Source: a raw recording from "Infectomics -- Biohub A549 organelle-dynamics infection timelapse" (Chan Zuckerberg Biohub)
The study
The archive films live A549 human lung adenocarcinoma cells on a combined label-free and light-sheet microscope (Mantis), uninfected or infected with dengue or Zika virus (both MOI 5), to follow cells and organelles over time. Each condition has 81 fields with these markers.

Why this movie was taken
It is one field of the uninfected control (well B2; no virus or vehicle added), for comparison with the infected wells. It was not chosen for what it shows and may be uneventful. Left: fluorescence, green = CAAX-mScarlet (plasma membrane), magenta = H2B-IFP (nucleus). Right: label-free phase of the same field, one plane. 0.260 µm per pixel; 11 frames, 120 min apart, from 5 to 25 h after the other wells were infected (taking the archive's 'hours post perturbation' as the first frame). The fluorescence is a projection that may not span the cells' whole depth, shown with gamma 0.7 and fixed contrast; the brightest parts can saturate. Bleaching, drift and focus are not corrected. Fields of one well can overlap, so they are not independent replicates.

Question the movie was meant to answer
How do the shape, position, number, membrane and nuclei of uninfected A549 cells change, if at all, over these 20 h?

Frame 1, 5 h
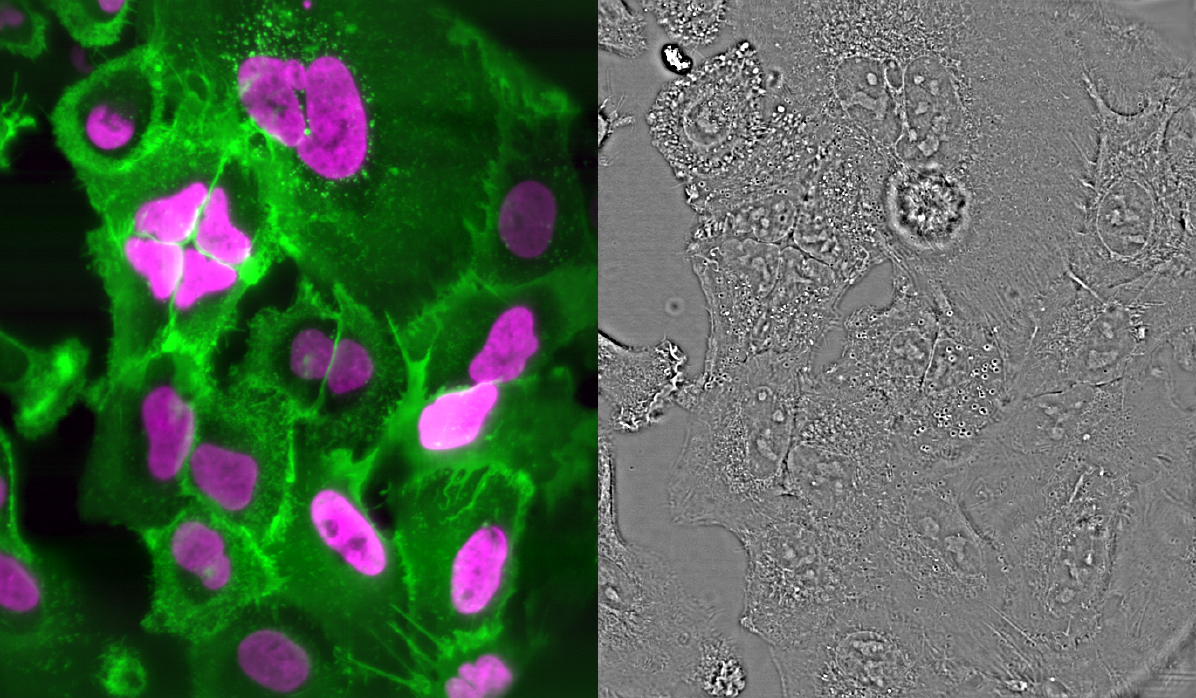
A549 cells are lung adenocarcinoma cells that grow as an adherent, migratory sheet. They spread on actin-driven lamellae, grip one another through fairly loose junctions and, in other work, divide about once a day. CAAX-mScarlet is lipid-anchored to the plasma membrane and also enters endomembranes, so it reports cell borders, protrusions and some vesicles; H2B-IFP reports chromatin. This uninfected well sets the baseline of movement, division and death against which dengue or Zika effects must be judged.

At 5 h the cells form a well-spread patch with a free edge facing bare substrate. Their margins carry fine filopodia and retraction fibres, and all clear nuclei are in interphase, with smooth chromatin and nucleolar gaps that phase also shows. Thin membrane seams run between paired nuclei and through a tight group of four, which suggests sister cells still pressed together after division, although infolded membrane in a multinucleate cell is possible. Two very large nuclei share a broad cell area with membrane puncta around them, probably endosomes or Golgi-derived vesicles in polyploid cells. H2B brightness varies widely, most likely from uneven reporter expression. A round, granular body in phase has no matching nuclear signal, so it may be a dying cell or remnant lying above the sheet.

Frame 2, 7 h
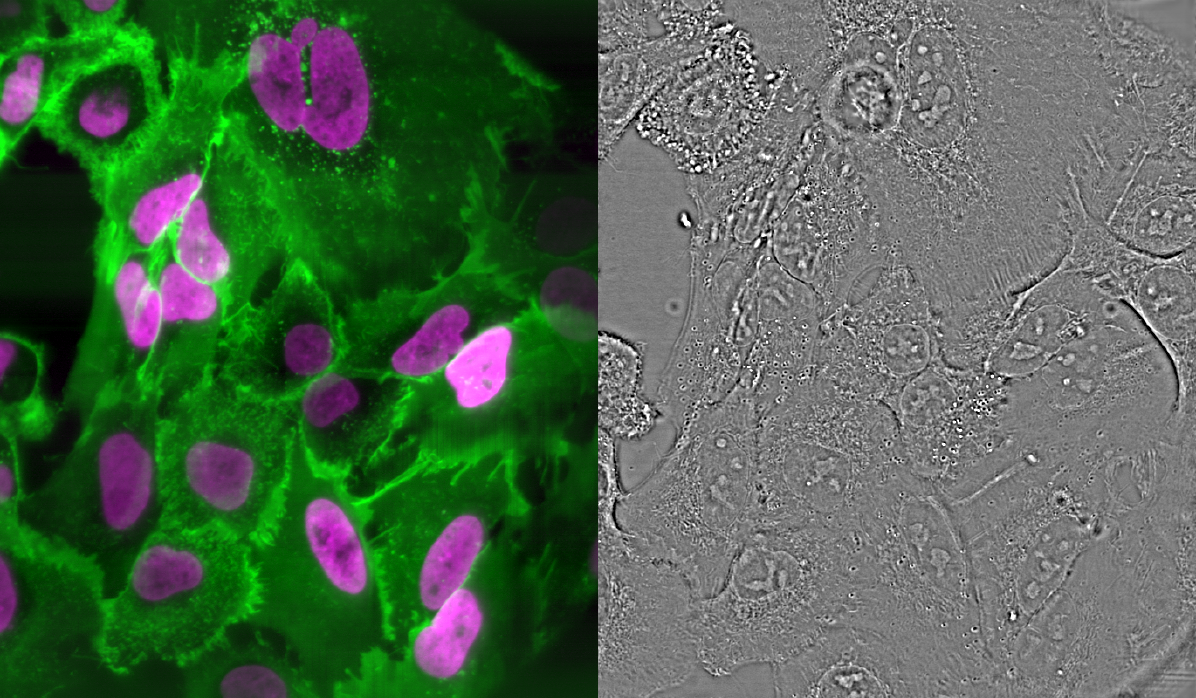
The uninfected sheet is loosening and rearranging, as cells crawl and trade neighbours without visible division. The dim pair settles an earlier doubt: its nuclei have rounded and drawn apart, each now within its own membrane-bounded territory, so these are separate cells, probably sisters whose shared contact is being remodelled. The group of four has likewise stretched into a file along the free edge. Its weaker H2B signal says nothing special about this group, because most nuclei here, and those in other fields of this well, lose about a third of their signal over these two hours, most likely through bleaching. A fifth nuclear profile appears in the file, but it may be overlap or a lobe uncovered by spreading.

Lamellae have largely closed the small gap beside that group, and the sheet has covered about half of the bare substrate on its free side. The giant nuclei stay together, with a smaller lobe or nucleus between them and membrane puncta still in the cleft. The round body has shifted over one of them, supporting loose material above the sheet. All clear nuclei remain in interphase, though a quick mitosis could fall between frames.

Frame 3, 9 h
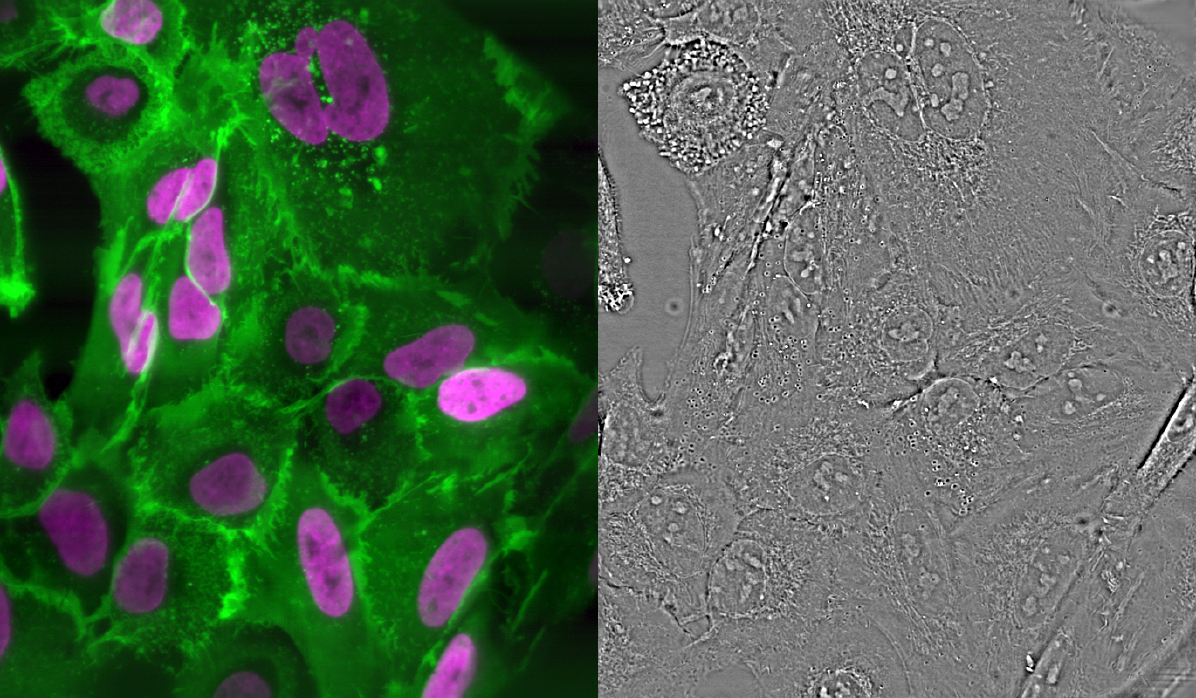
The sheet keeps rearranging by crawling rather than dividing. At the lower edge, two touching nuclei have pulled apart, and the dim pair has separated further, with a membrane seam between them. To the left, a cell has moved in toward the narrowing gap. Its neighbour across the bare substrate has thinned to a strip ending in a bright, probably adhesive, foot.

In the file of nuclei, a membrane seam now cuts the top one into two profiles. Together they cover about the area of the earlier nucleus and have smooth chromatin, so an infolded membrane grooving one nucleus, or cells sliding over each other, seems likelier than mitosis. The small lower profile persists behind its own seam, making a real nucleus or stable lobe likelier than chance overlap.

The giant nuclei stay paired while the CAAX puncta around them coarsen: those larger than about 4 µm² roughly double, with a much smaller change in the total. Small vesicles may be fusing or swelling into larger endosomes or lysosomes, though a focus shift could contribute. The round body has left them, exposing their nucleoli in phase and confirming it was loose material.

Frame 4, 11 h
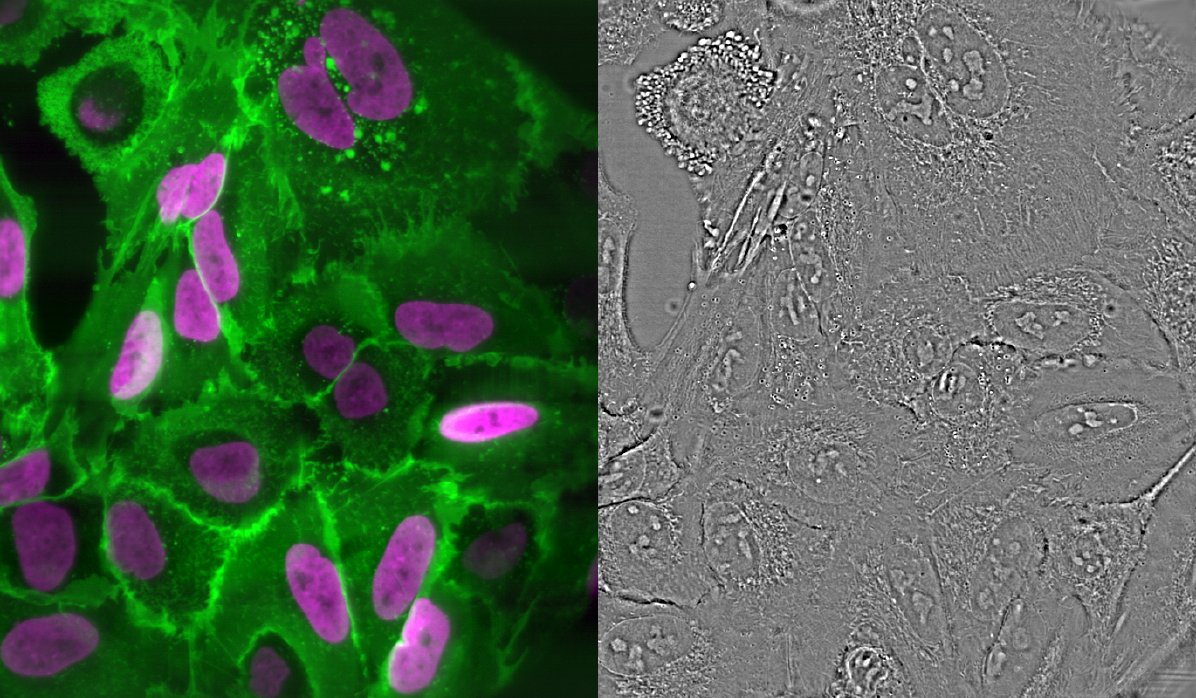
The sheet is still remodelling its contacts by crawling, and no visible nucleus shows mitotic chromatin. The dim pair reverses course: its nuclei come back together across the seam, so these probable sisters are not steadily dispersing and their contact holds. The brightest nucleus separates from its upper neighbour and narrows, with a clear cell border now between them, as expected if its cell is being elongated. A spindly cell, obvious in phase at 9 h, has probably moved its body leftward, bringing in a dim nucleus and trailing a long process. Its dark CAAX territory suggests weak reporter expression.

In the file, the lower two profiles now form one smooth nucleus, so the "fifth nucleus" was more likely a lobe or membrane fold than a separate nucleus. Across the bare gap, the thinned cell has spread back in with its nucleus, narrowing the gap. The granular, thick cell at the gap's upper edge has a smaller, fainter H2B signal, from early decline or simply from moving out of focus. Puncta still surround the paired giant nuclei.

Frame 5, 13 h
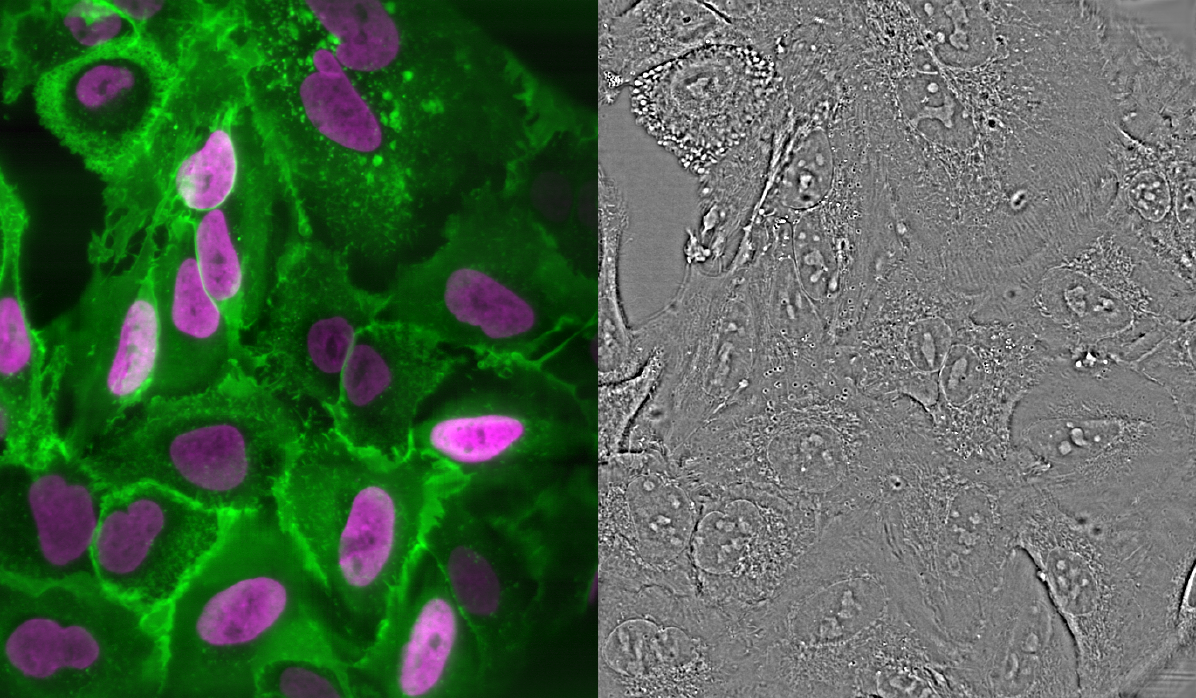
The uninfected sheet is still reshuffling by crawling, with no mitotic chromatin in any visible nucleus. Near the lower edge, two neighbouring cells have drawn apart: their nuclei have separated and one has turned, while broad, frilled CAAX-rich margins replace the thin seam. Those margins probably reflect overlapping lamellae as the contact is rebuilt. The dim pair has swivelled side by side across an intact seam, suggesting that these sisters move as a unit.

In the file, the top nucleus is again a single smooth oval, with membrane curving along its side, which favours a temporary groove or fold over division. Several lower-left nuclei are more indented, probably from cytoskeletal pressure as their cells change shape.

The giant nuclei slide past one another, and their puncta spread farther around them. The granular cell at the gap now shows a sharper nucleus with a clear nucleolus, so its earlier faintness was probably focus or cell height rather than decline.

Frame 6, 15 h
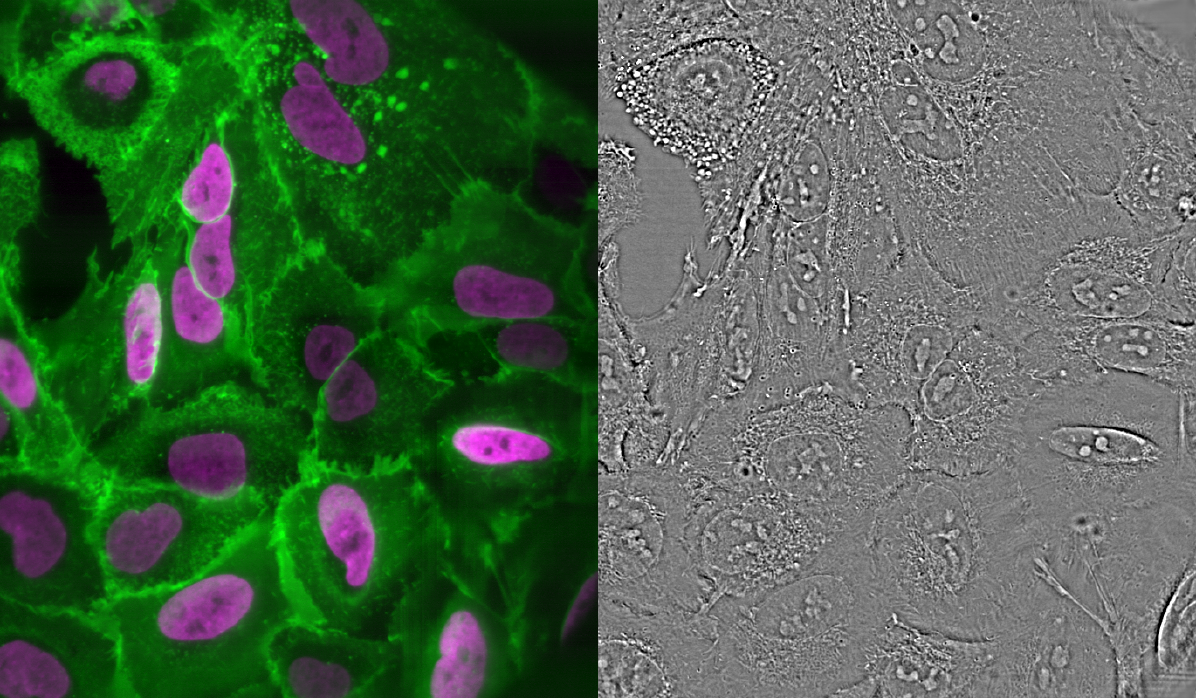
The uninfected sheet keeps exchanging neighbours and closing its gap, with no mitotic chromatin visible. The largest change in nuclear shape is near the lower edge: a smooth oval nucleus now tapers into a narrow tail, while its cell's border becomes a thick, frilled CAAX-rich rim on the upper and left sides. The nucleus is probably being squeezed or pulled by the cytoskeleton as the cell remodels its contacts. Its chromatin shows no fragmentation that would suggest apoptosis.

To its right, the dim nucleus has left its former place, and phase shows thin strands there, probably retraction fibres from a cell that crawled away. Another weakly labelled cell has moved in beneath the upper-right nucleus, likely from the field's edge, so local counts change through migration. The brightest nucleus narrows further but keeps distinct nucleoli, which argues against mitotic entry.

The dim pair retains its seam. The small profile between the giant nuclei stays attached to the lower one as it moves, favouring a nuclear lobe over a separate nucleus.

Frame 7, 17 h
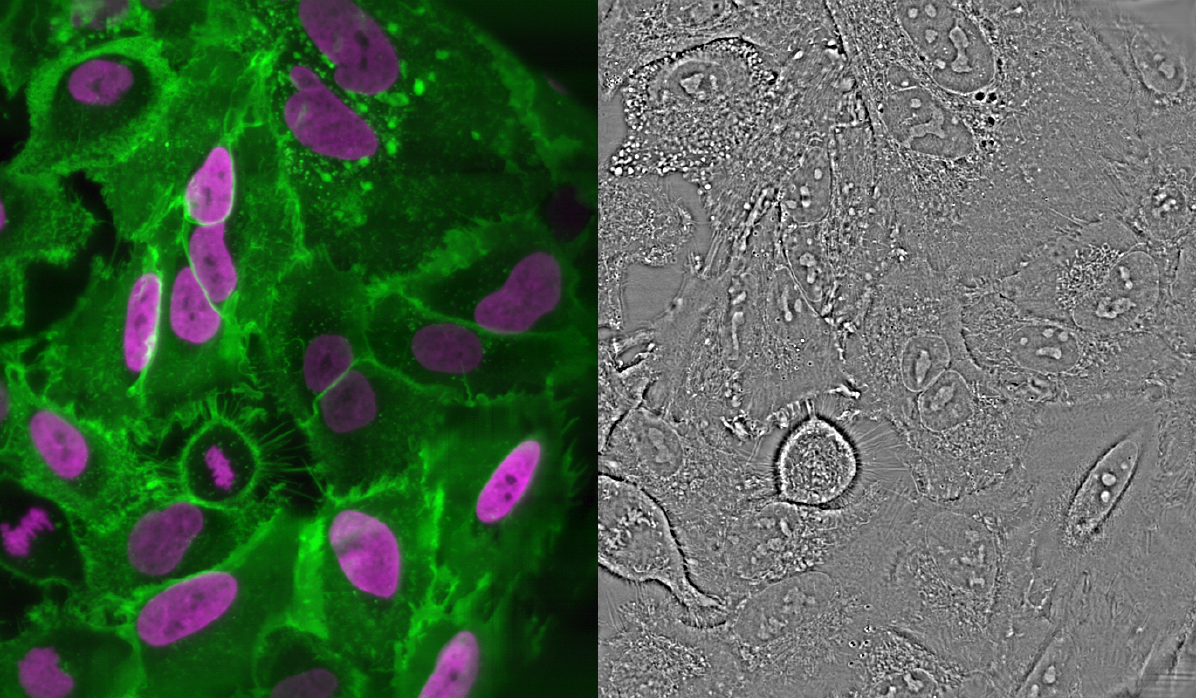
Two uninfected cells have entered mitosis, the first clear divisions in this field. The cell left of the dim pair, still flat with a smooth interphase nucleus at 15 h, has rounded up and condensed its chromosomes into a ragged bar, most likely a metaphase plate seen edge-on. As its lamellae withdrew, it left CAAX-labelled retraction fibres radiating across newly exposed substrate. In other adherent cells such fibres keep a dividing cell anchored and help orient its spindle [PMC7614879]. At the left edge, the cell with the indented nucleus now has compact chromatin with projecting arms, probably prometaphase or an incompletely aligned metaphase. It has only partly rounded, keeping a tail in phase. A third cell, in the lower-left corner, may have just divided unseen: its large nucleus has been replaced by a much smaller, crumpled one with denser H2B and no nucleoli visible in phase, as expected of a daughter whose sister lies outside the field, though a nucleus crumpled in a contracting cell is possible.

The tapered nucleus has lost its tail and become a smooth oval, confirming reversible deformation rather than damage. Elsewhere, crawling continues: lamellae take about two-thirds of the remaining bare gap near the upper left, the dim right-hand nucleus moves toward the sister pair, whose seam holds, and the brightest nucleus swings upright.

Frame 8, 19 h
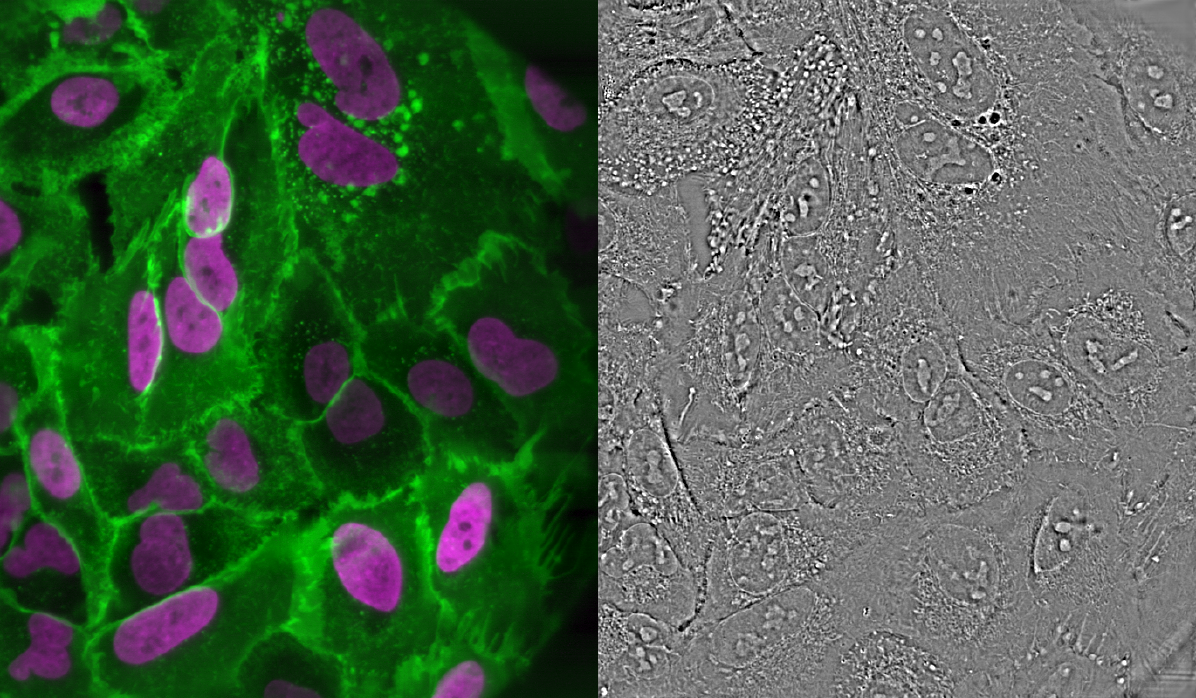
Both mitotic cells appear to have divided and respread within two hours. Where the rounded cell with the metaphase plate stood, two nuclei of similar dim H2B intensity now lie in flat cells on either side of a CAAX border, so chromosome segregation and at least furrowing are finished, although abscission itself is not resolved. The daughters have re-covered the bared substrate, probably by spreading back along their retraction fibres, as daughters of other adherent cells do [PMC7614879]. Their nuclei are small and indented, the lower-left one most. Phase already shows nucleoli in them, so their envelopes have re-formed, and the indentation probably comes from spreading cells deforming soft, newly rebuilt nuclei. At the left edge, a lobed nucleus and another cut off by the field border have replaced the condensed chromatin and are probably the second pair of daughters. The crumpled nucleus in the lower-left corner has also become deeply lobed and regained nucleoli, which strengthens the case that it too is a recent daughter.

The bare gap near the upper left has shrunk to a slit as neighbouring lamellae advance. The dim sisters keep their seam, while CAAX-rich borders now outline their territories more fully, probably as contacts with neighbours tighten. At the upper-right edge, a cell entering from outside has brought its nucleus further into view, so the nuclear count rises through both division and migration.

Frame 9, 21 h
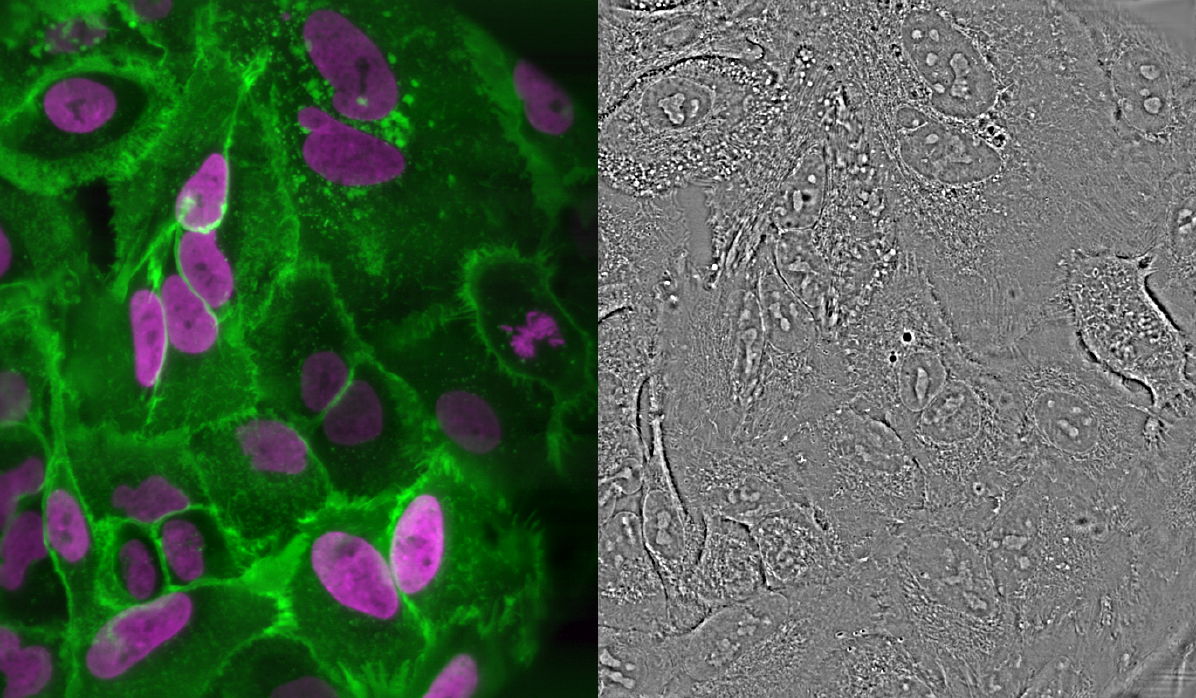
The uninfected sheet is still cycling. A third cell has been caught in mitosis, and another has apparently divided between frames. The lobed, smooth nucleus to the right of the dim sisters has lost its envelope outline and nucleoli and condensed into a cluster with projecting chromosome arms, most likely prometaphase. Its cell has drawn inward and thickened in phase while staying tethered by short CAAX-rich fibres.

At lower left, two compact nuclei separated by a CAAX border have replaced a single larger one. The two thick cells around them suggest recently formed daughters, so the whole of mitosis fitted within two hours.

Of the earlier daughters beside the dim pair, the upper one's nucleus has turned at an almost unchanged area of about 230 µm², while the other's stays lobed. The brightest nucleus has moved up against the once-tapered nucleus on its left, with a CAAX seam between them; these two were more than 15 µm apart from 11 to 17 h, so crawling has made a new close pairing. The bare gap has not closed further.

